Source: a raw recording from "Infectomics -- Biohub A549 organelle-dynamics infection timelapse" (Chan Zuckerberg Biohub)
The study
Live human A549 lung adenocarcinoma cells carrying a fluorescent organelle reporter are imaged in 3D over time on Mantis, a label-free and light-sheet microscope, either uninfected or infected with Zika or dengue virus (both MOI 5).

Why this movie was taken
It is one of 12 uninfected control fields (wells B1 and B4; no virus or vehicle added) for comparison with the infected wells; it was not chosen for an event. Top: light-sheet fluorescence, green = G3BP1, a cytosolic protein that gathers in stress granules. Magenta is a viral sensor channel, but this well shows only background there, so its cells appear to lack the sensor. Bottom: label-free phase of the same field, one plane. 0.190 µm per pixel; 22 frames, 27.8 min apart, 5 to 14.73 h after the other wells were infected (assuming the archive's start time is the first frame). The record gives "2" for empty frames shown black, probably a count. Fluorescence is a projection that may not span the cells' whole depth, reduced in size, gamma 0.7, fixed contrast; the brightest parts can saturate. Bleaching, drift and focus are not corrected. Fields of one well may overlap.

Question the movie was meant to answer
Without virus, how do G3BP1 distribution and brightness, and cell shape, number and behaviour, change or stay the same over about 10 h?

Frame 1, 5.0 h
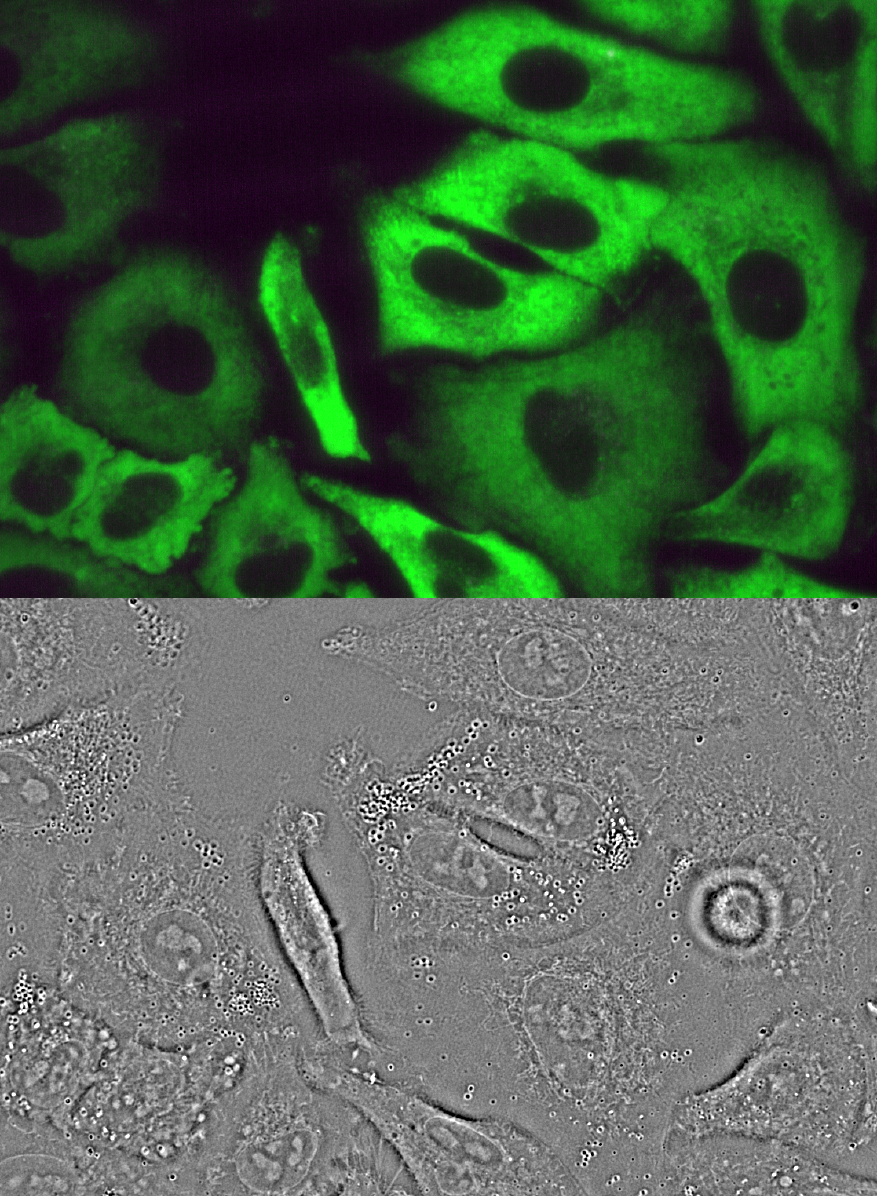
These A549 cells are resting with their stress-granule machinery disassembled: G3BP1 is spread through the cytoplasm of every cell, largely kept out of the nuclei, with no clear cluster of granules. G3BP1 is an RNA-binding protein. In other work, when stress halts translation and ribosomes run off, the exposed mRNA binds G3BP1 and drives it to condense into granules within minutes to an hour. Smooth signal therefore suggests that no strong stress response is under way, although very small granules could escape this projection. Flaviviruses are known to interfere with this pathway, so these uninfected cells show what G3BP1 does from culture and imaging alone.

Reporter level differs severalfold between neighbours, probably from uneven expression, while thickness adds to it: the narrow, weakly spread cell is intense and has strong phase edges, whereas the broad cell below the central pair is dim. That pair, similar in brightness and nuclear shape and separated by a slit, may be sisters from a recent division. Phase shows interphase nuclei with prominent nucleoli, and refractile droplets or vesicles clustered in the cytoplasm, probably lipid droplets or lamellar bodies. Open substrate remains, leaving room to spread and migrate. The round body over the right-hand cell lacks matching G3BP1 signal and may be a detached cell or debris.

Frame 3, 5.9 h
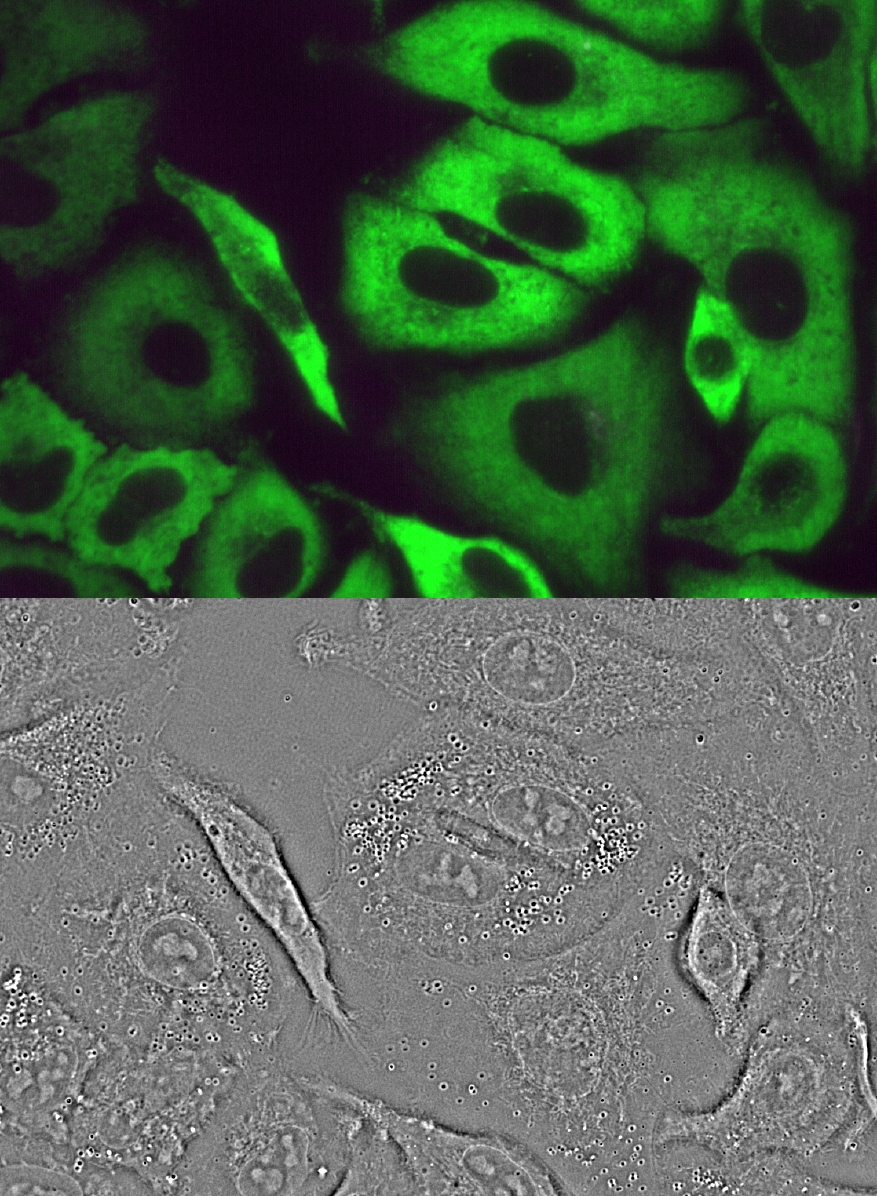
These unstressed cells keep G3BP1 dispersed while they migrate and reshape: the cytoplasmic signal remains smooth, with no granule clusters even in the cells that moved most.

The narrow cell is crawling into the open substrate. Its front has advanced well beyond its earlier position while its rear has followed only a little, so the body is longer. Phase shows fine fibres fanning from the tapered rear, probably retraction fibres left where adhesions hold as actomyosin pulls the rear in.

A small, G3BP1-bright spindle cell with its own nucleus now lies against the right-hand cell, close to where the round body was, and that body is gone. My earlier "detached cell or debris" reading probably needs correcting: a living rounded cell above the fluorescence depth may have settled and attached. Arrival from elsewhere, or rounding for division, remains possible. Its brightness probably reflects its compact thickness as well as expression.

The presumed sisters stay paired across their slit, while the dim cell below extends a lobe into the gap beside them.

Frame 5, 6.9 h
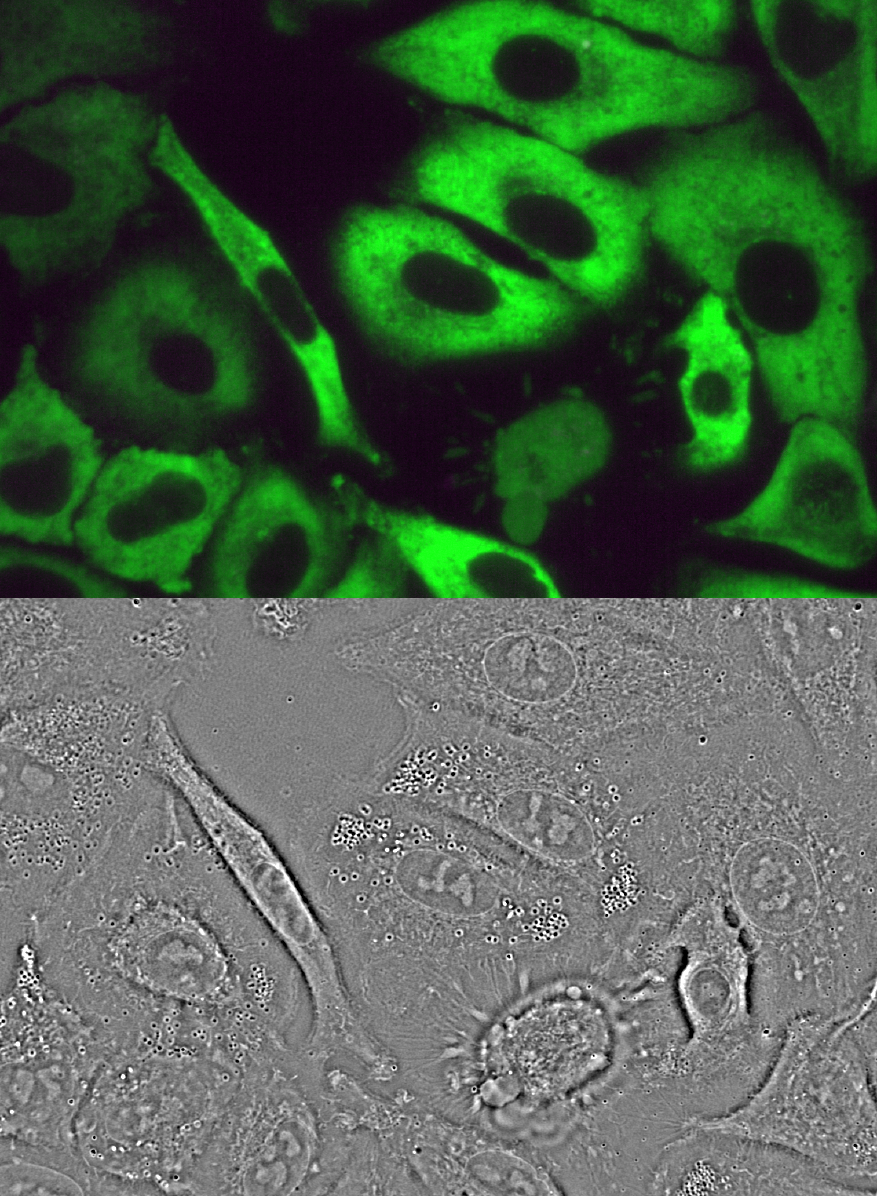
The dim, broad cell beside the presumed sisters has pulled in and rounded, most likely entering mitosis. By 6.4 h it had shrunk to a triangle trailing long retraction fibres, and G3BP1 filled its former nuclear space except for a small irregular dark core. This fits nuclear envelope breakdown, with condensed chromosomes excluding the protein. Now it is smaller and rounder, with bulging blebs, and faint G3BP1 patches surround it, probably cytoplasm left along retraction fibres. Mitotic rounding normally combines adhesion loss, cortical actomyosin tension and osmotic pressure. The coarse blebs could instead mean apoptosis; no division is visible yet to settle it. G3BP1 forms no granules in this cell.

The newly arrived spindle cell has lengthened and put out several protrusions, supporting attachment and spreading. The narrow cell is extending at both ends: its former rear now carries a ruffled foot, so it is no longer simply crawling one way. Neighbours keep G3BP1 diffuse.

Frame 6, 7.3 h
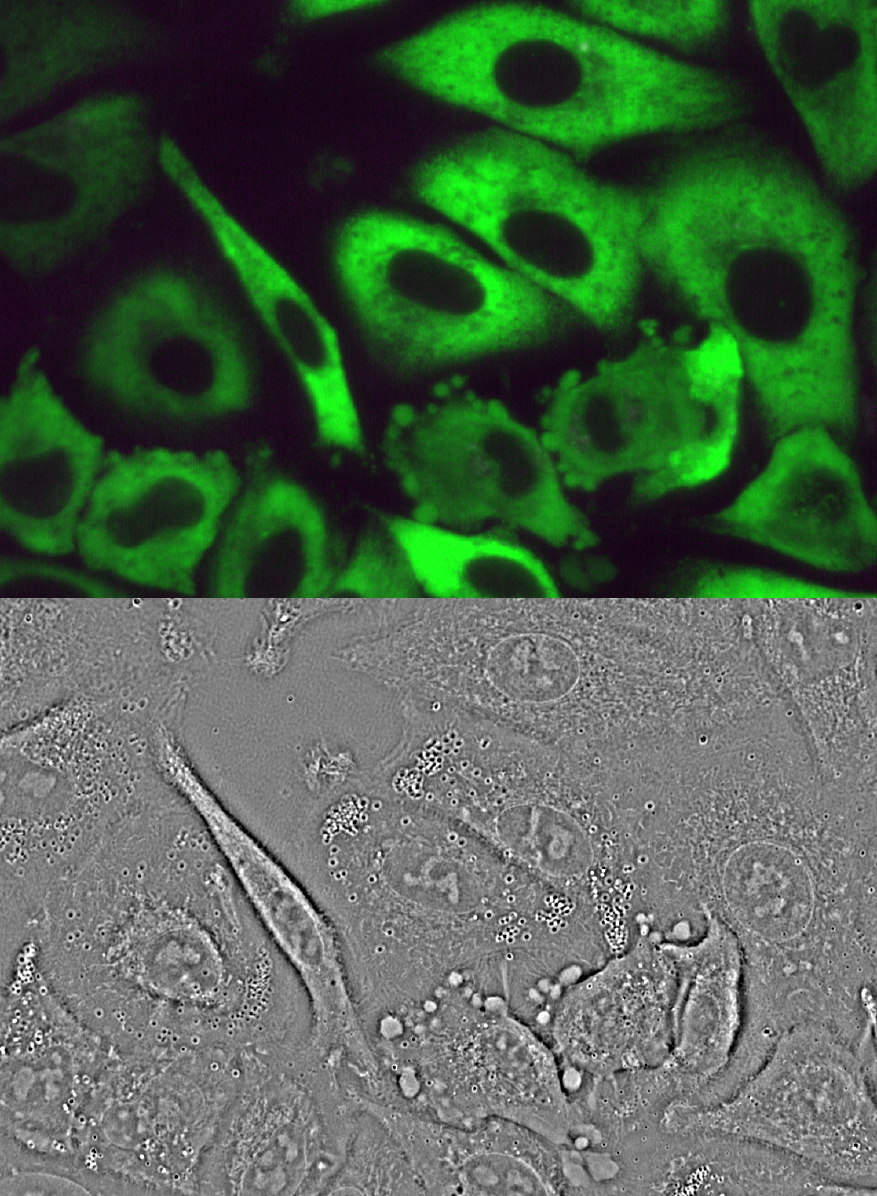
The dim rounded cell has divided, so its earlier rounding was mitotic, and the apoptosis alternative I raised can be dropped. Two daughters of similar size and G3BP1 brightness now occupy its place, each with one smooth-edged space free of G3BP1. Those spaces suggest that chromosomes have segregated and new nuclear envelopes are excluding the protein again. Anaphase and furrowing fell between frames, and any midbody bridge is unresolved.

Both daughters are already flattening into the area the mother had vacated, but small blebs still crowd their outer margins. These are probably places where actomyosin pressure pushes out weakly anchored membrane, as is common around cytokinesis. The left nucleus is kidney-shaped, probably still moulded by spindle forces.

The right daughter now presses against or overlaps the small bright cell, which has become a crescent, probably squeezed between its neighbours. G3BP1 forms no clear granules in the daughters, so division proceeded without a visible stress-granule response. Among the neighbours, the cell below the narrow cell's lower end shows a single tiny G3BP1 focus beside its nucleus. One fixed juxtanuclear dot is unlike the scattered granules of a stress response; it could be a lone condensate or protein gathered near the centrosome.

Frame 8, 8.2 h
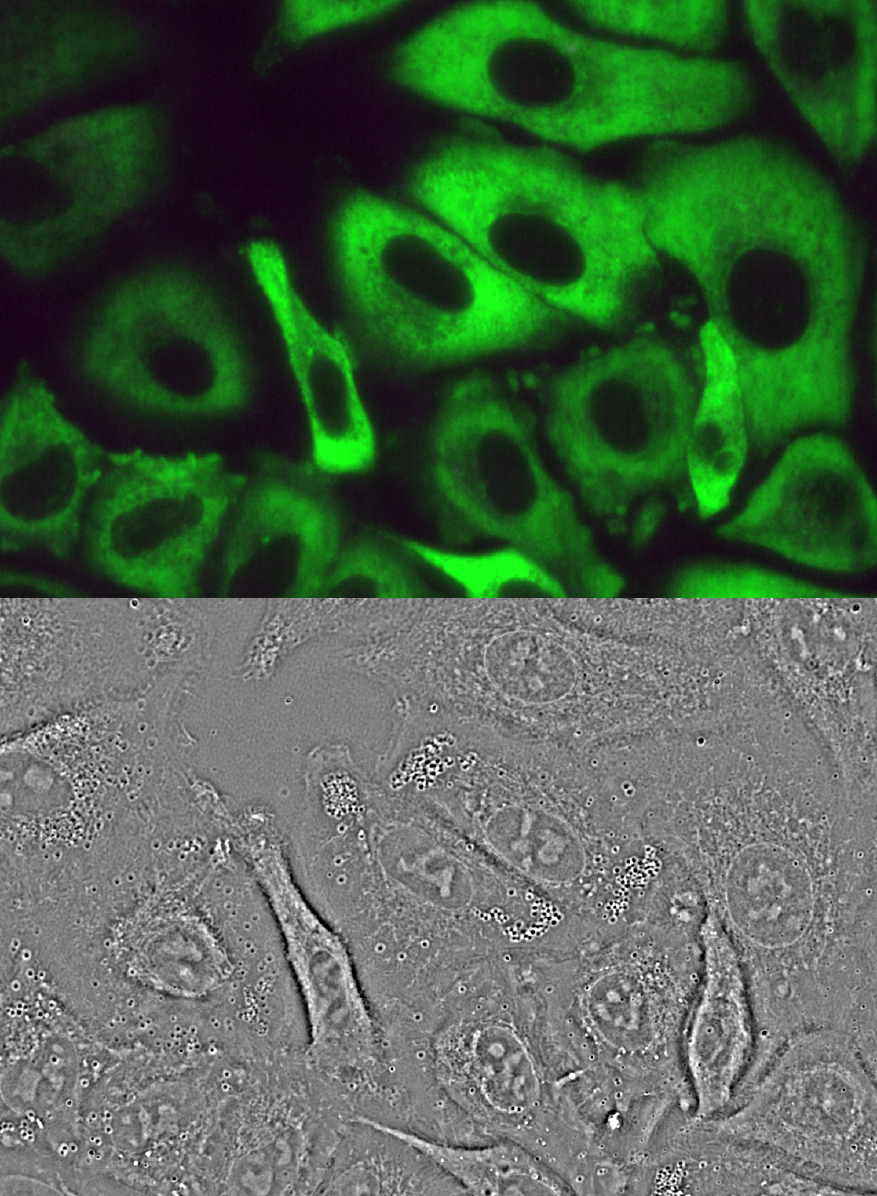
The two daughters are rebuilding interphase architecture. Their nuclei have become larger, smooth ovals that exclude G3BP1, and the left one has lost its kidney shape. Phase shows distinct nucleoli in both by 7.8 h, indicating that nucleolar reassembly is well advanced. Import and chromatin decondensation probably drive the swelling. The largest blebs had gone by 7.8 h and the margins flattened further by 8.2 h, as expected when the cortex relaxes and adhesions re-form, but small blebs still fringe the right daughter. Between the daughters lies a short refractile rod with a denser bulge at its centre, the form of a midbody with its two arms, so this is probably the remaining bridge, though no marker identifies it.

The narrow cell pulled its long upper arm back sharply by 7.8 h, then stopped shortening. Phase at 7.8 h shows a thin strand left along the arm's old path, so this looks like a cell body recoiling while a tether stayed attached; by 8.2 h small ruffles at the blunt tip suggest renewed probing along it. Its lower end remains broad and G3BP1-bright, probably partly from thickness.

The small bright cell has straightened into a spindle as the right daughter separated from it. The presumed sisters have nearly closed their slit. Apart from the single juxtanuclear focus in the cell below, which persists, G3BP1 stays diffuse, so mitotic exit and rapid retraction triggered no visible granules.

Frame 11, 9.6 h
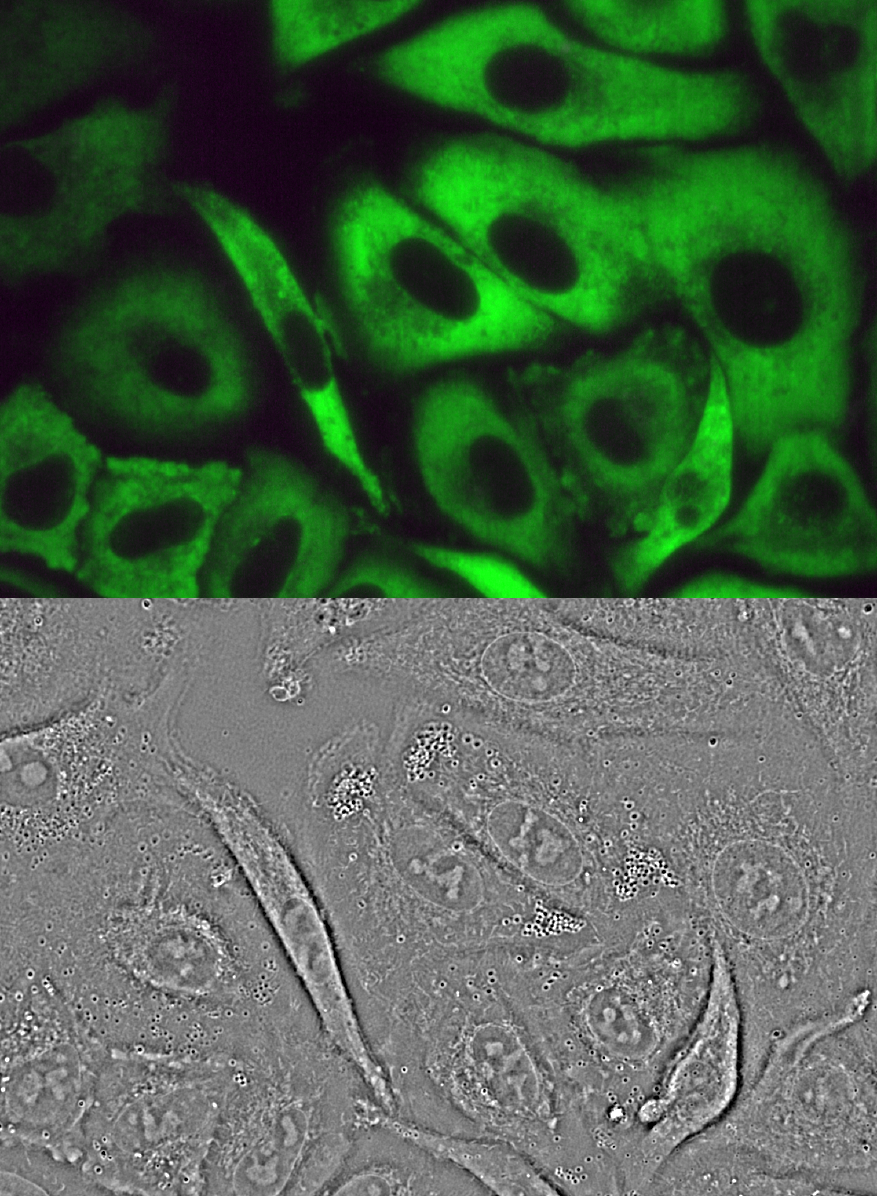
The narrow cell has committed again to extending into the open substrate, so the retraction seen by 7.8 h was a temporary setback. Its upper end moved in a burst rather than steadily: it crept at first, then advanced about 15 µm between 8.7 and 9.2 h. By 9.6 h its G3BP1-filled front has held there while phase shows a thin lamella at the tip, probably driven by actin polymerisation. Its broad lower foot collapsed by 8.7 h into a tapered tail, yet the tip stayed anchored and reached slightly farther out, so the cell is stretching more than translocating. G3BP1 remains brightest behind the nucleus, probably because cytoplasm is thickest there.

The daughters are spreading at different rates. The left has a smooth margin, whereas the right has a thin, ragged skirt that still carries small blebs around its perinuclear G3BP1. The probable midbody was last visible at 9.2 h and is gone at 9.6 h, compatible with abscission but not proof of it.

The small bright cell has sent a process downward beside a rounded, G3BP1-containing protrusion, probably a bleb. The lone juxtanuclear focus in the cell below the narrow cell's tail is still single and has not multiplied; elsewhere G3BP1 is diffuse, so motility and spreading elicit no visible stress-granule response.

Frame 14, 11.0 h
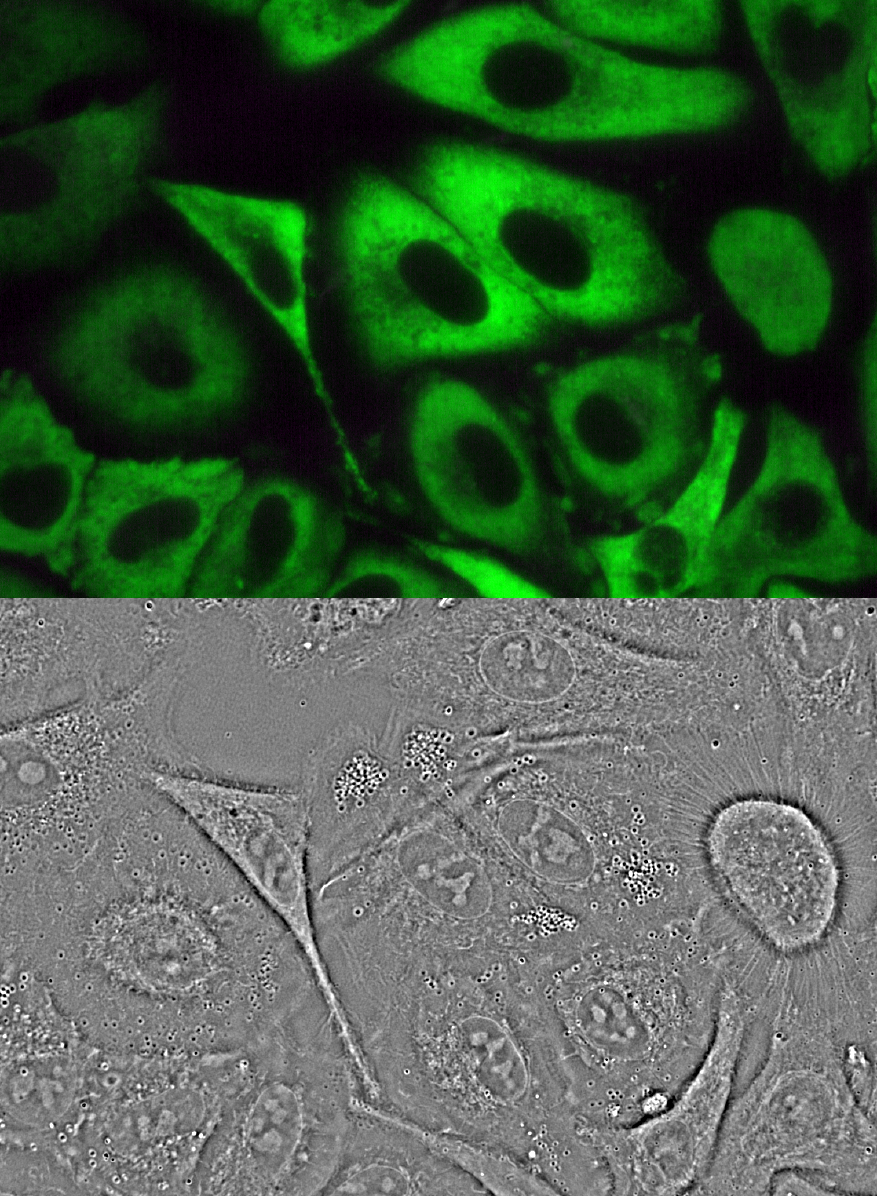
The broad right-hand cell has probably entered mitosis. Its nucleus still excluded G3BP1 at 10.6 h, when its margins had begun to draw in. By 11.0 h it is a compact oval, fringed in phase by radiating retraction fibres, and G3BP1 fills it without a nuclear gap, consistent with nuclear envelope breakdown. Cortical actomyosin and osmotic pressure probably drive the rounding, while the fibres mark its former footprint and can guide respreading. Its smooth outline contrasts with the earlier divider's coarse blebs. Chromosomes are not resolved, so mitosis remains an inference.

The narrow cell is now translocating as well as stretching. Its front has widened into a triangle with a concave edge, probably spanned between two adhesive corners, and its nucleus has advanced. The G3BP1-rich cytoplasm behind the nucleus has drained forward, leaving a thread-like, still-anchored tail.

The right daughter's perinuclear cytoplasm is smoother, though its margin keeps blebs. G3BP1 still forms no stress-granule clusters.

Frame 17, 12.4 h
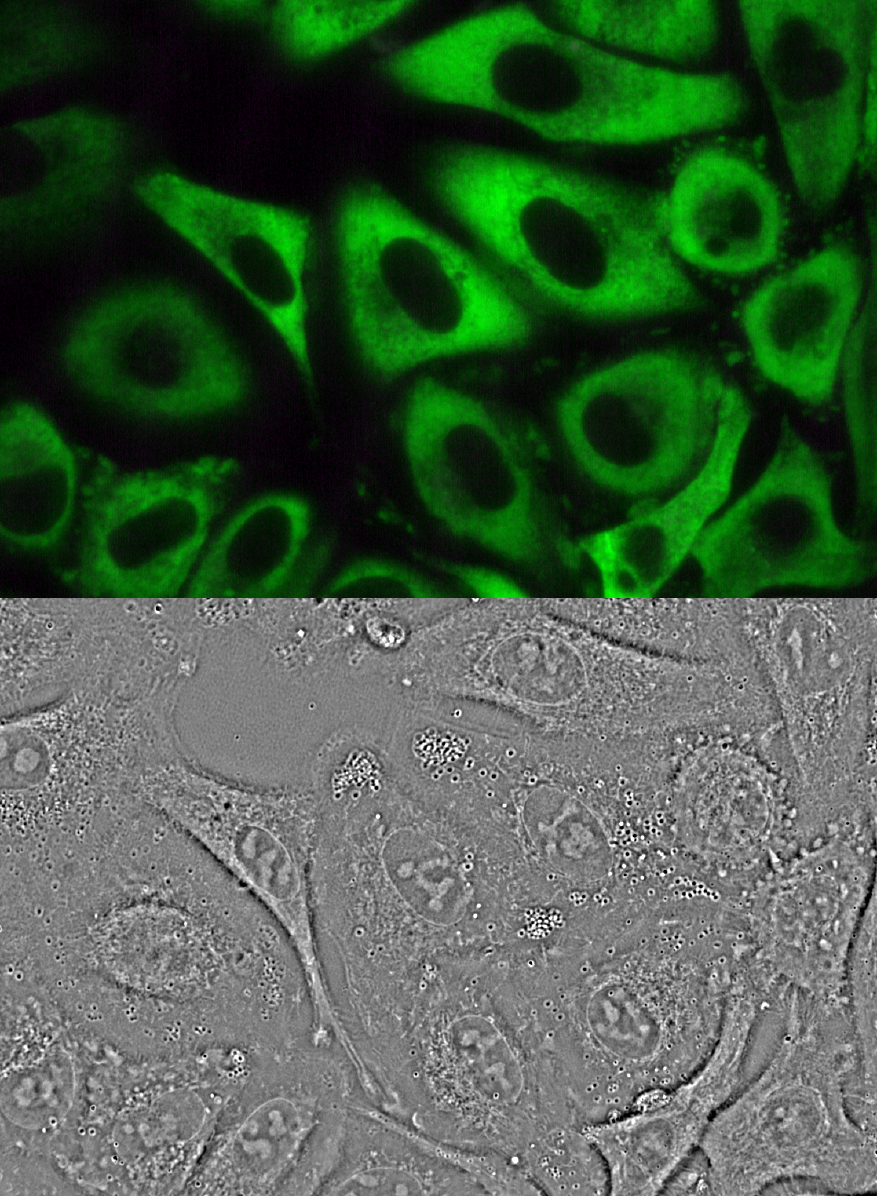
The broad right-hand cell has divided, confirming the mitosis I inferred. It tightened into a sphere by 11.5 h, and by 11.9 h phase showed two similar-sized daughters joined at a narrow contact, probably the intercellular bridge. Each then had only a small, irregular zone without G3BP1, probably compact chromatin. By 12.4 h those zones had enlarged, consistent with nuclear re-formation and swelling, while the daughters flattened into the mother's footprint. The upper daughter also has a small separate dark spot: perhaps a nuclear lobe, a micronucleus from a lagging chromosome, or a vacuole. G3BP1-positive dots around both margins are probably blebs or cytoplasm on retraction fibres; their peripheral position argues against stress granules.

The narrow cell has broadened around its nucleus with little further advance. G3BP1 has faded from its tail, yet phase shows the tail still anchored. Thin G3BP1-bearing margins of other cells fade over the same frames, so the fluorescence probably now samples higher in the cells and misses the low tail; cytoplasm draining forward is possible but not shown. The presumed sisters' G3BP1-rich bodies have separated, but phase suggests thin cytoplasm still spans between them, which the same depth effect would hide.

